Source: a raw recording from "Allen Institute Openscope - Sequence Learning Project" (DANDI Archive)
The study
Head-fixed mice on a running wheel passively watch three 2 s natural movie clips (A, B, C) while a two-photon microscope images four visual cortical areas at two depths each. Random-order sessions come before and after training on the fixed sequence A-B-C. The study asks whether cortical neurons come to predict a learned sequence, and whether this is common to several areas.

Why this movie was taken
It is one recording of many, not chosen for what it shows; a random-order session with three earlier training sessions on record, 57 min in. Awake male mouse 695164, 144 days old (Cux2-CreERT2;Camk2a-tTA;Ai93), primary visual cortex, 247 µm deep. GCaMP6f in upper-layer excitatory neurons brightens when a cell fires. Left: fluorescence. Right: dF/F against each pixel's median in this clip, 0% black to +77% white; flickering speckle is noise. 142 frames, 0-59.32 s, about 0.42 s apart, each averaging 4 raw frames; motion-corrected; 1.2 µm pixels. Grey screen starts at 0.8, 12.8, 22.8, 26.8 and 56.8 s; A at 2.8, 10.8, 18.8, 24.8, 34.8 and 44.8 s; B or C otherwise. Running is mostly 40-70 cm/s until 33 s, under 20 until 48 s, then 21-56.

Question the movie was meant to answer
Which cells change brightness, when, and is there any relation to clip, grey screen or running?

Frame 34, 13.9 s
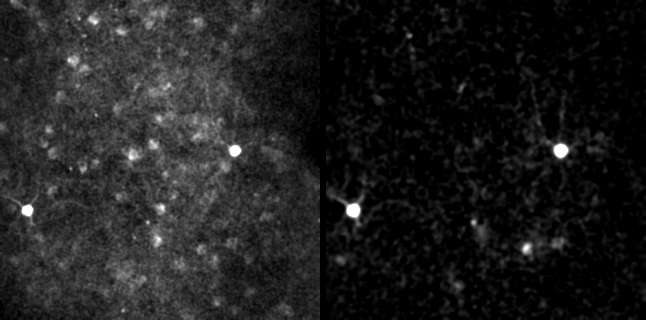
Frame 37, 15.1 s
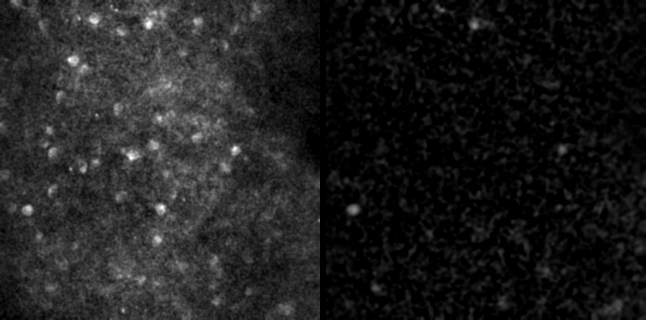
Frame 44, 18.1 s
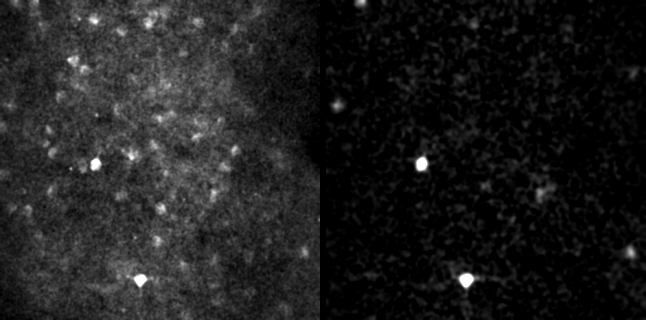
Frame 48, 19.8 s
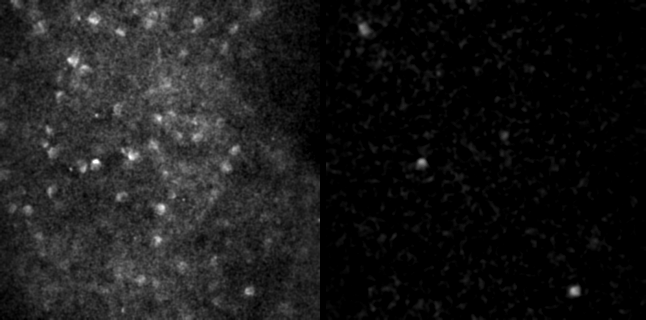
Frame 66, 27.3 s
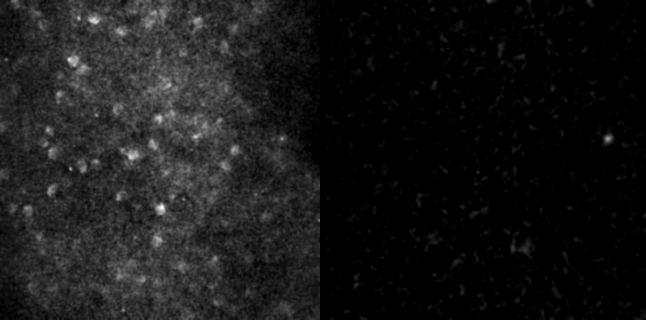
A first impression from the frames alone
The neuron that burst in grey also rises at the same latency in C, so its grey burst may reuse a clip-driven response. My notes treated the intense burst 1.1 s into the 12.8 s grey as unrepeated firing. The contact sheets show a moderate rise at the same soma position at 21.9 s (1.1 s into C) and 32.0 s (1.2 s into C). The slow fade of this soma until about 16.0 s, which I read as trailing spikes, also ends about 1.2 s into C. This cell may therefore be a C-related neuron whose strongest event came without a movie, at the latency it uses within C. That would fit internally generated reactivation or an expectation signal. It would not fit simple A-B-C prediction, because A preceded that grey. It is not raised at 18.1 s in the second C, so the C link is unreliable and chance is possible. The rises are seen; the shared cause is a guess.

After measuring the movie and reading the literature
V1 neuron's grey-screen burst versus its clip C timing
One visual-cortex neuron burst once during a blank screen at about the delay at which it weakly brightened in 4 of 10 showings of a movie clip, but one burst, with a second blank-screen event at another delay, is not enough to show that the brain replayed the clip.

The decisive test, this neuron's firing aligned to C and grey over the whole session, cannot be run on a 59 s excerpt. What follows concerns one cell.

The events are real and the reader saw them correctly. A soma near the left margin is quiet for the first 0.66 s of the grey screen at 12.8 s, then fires a burst that lights its dendrites and clips the display. The same soma brightens moderately at 21.9 s and 31.6-32.0 s, about 1.1 s into clip C. The events share one footprint, unlike the neighbour's, and sub-pixel motion, neuropil and drift do not explain them. Averaging four raw frames blurs time to 0.42 s, so "same latency" means the same bin, and display clipping hides the burst's true size.

The reader's C count needs correcting. The second C has a small rise at 17.67 s, and a rise at 15.57 s sits on the burst's decay. In the matching window the cell answered 4 of 10 C's against 1 of 19 other stimuli, the one being the grey burst: 4/4 before 33 s, 0/6 after, and 0/9 in a training movie five days earlier. The split is post-hoc. With its search included p is 0.0125 for this cell, but it is the best of 28 ROIs, so about 0.35 corrected. C preference is suggestive only. Every hit came during fast running, yet two later C's at 39-56 cm/s failed; gaze is unknown.

The reader also missed a second grey event at 1.81 s, off the C latency. With two randomly timed events, at least one match has a chance of about one half. Pooled over five random-order movies, 3 of 6 pairs match against 2.35 expected (p=0.44), a weak test dominated by this movie. On the other side, two other cells here do have a grey event near their clip latency, and the burst exceeds any C event. Both greys with an event followed A; three after grey or C were silent. A partner cell burst in the same frame, but the pair is otherwise uncorrelated. The neighbouring C cell had its largest burst during B, so off-clip maxima occur elsewhere.

Timed grey firing after sequence training is known in V1 populations (PMC10849505), as are timed movie episodes with changing gain (PMC8397750). A single burst at a cell's own clip latency would be new, but is not shown.

Inference: weak C response plus coincidence about 60%, no true C preference 20%, A history 10%, reactivation 8%.

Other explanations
1. No true C preference, about 20%. For: corrected p about 0.35 over 28 ROIs, 0.085 for this cell without the split; 0/6 late C, 0/9 in training. Against: p=0.0125 for this cell with its own search; circular shift without the burst p=0.0076, but p=0.14 with it.
2. Offset or history effect of A, about 10%. For: both greys with an event (12.8, 26.8) followed A; greys after grey or C (0.8, 22.8, 56.8) had none. Against: 2 cases, latencies 0.7 s apart, and the second event's 0.42 s frame overlaps B onset.
3. Internally generated reactivation of the C response (the proposal), about 8%. For: latency match and lit dendrites; the cell at (236,150) bursts in the same frame. Against: one event, second grey event off latency, three silent greys, pooled test null; correlation with that cell of 0.80 falls below 0.19 without the burst, and its own later events are in both C and B.
4. Artefact, under 2%: motion, neighbour bleed, neuropil, baseline drift.
Cause of the C loss: all hits came at 40-70 cm/s and the training movie was stationary, but C at 52.8 and 54.8 s failed at 39-56 cm/s. Gaze and pupil are not available.

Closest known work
Nearest, PMC10849505 (passages read): after multi-day passive sequence exposure, V1 L2/3 is more active when an expected element is omitted, and cells show timed activity in grey between sequences (about 300 ms after onset). Same: L2/3, passive sequence training, timed firing in grey. Different: gratings, trial averages, grey always after a sequence. Left as new, if true: a single burst at the cell's own movie-clip latency; this is not established here.
PMC8397750 (passages read): V1 neurons give sparse episodes precisely timed in a repeated natural movie, with gain unstable over weeks. Same: fixed latency, changing gain. Different: their change is across sessions, ours within a minute; no grey link in the passages read.
PMC8397766 (passages read): movie responses drift across sessions in V1 neurons; compatible with absence in training 5 days earlier.
PMC8376248 (abstract only, not opened): spontaneous and evoked ensembles tracked over weeks in V1, not tied to clip latency.

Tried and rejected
Motion (whole-pixel a check, sub-pixel), neighbour contamination, neuropil, drift, duplicate frames, sham spots and ROI variants. A stable target-partner ensemble: rests on one event. Running alone as the gate: late running C's failed. A population habit of grey events at clip latency: 3/6 vs 2.35, low power; rec_16014619 gave only 18 ROIs, and three of the four other random-order movies gave no testable pair. C preference after correction over ROIs: not significant. rec_16015586 is another depth and does not contain this cell (registration r=0.17). The first sub-pixel motion attempt failed on a library argument and was redone in a check.

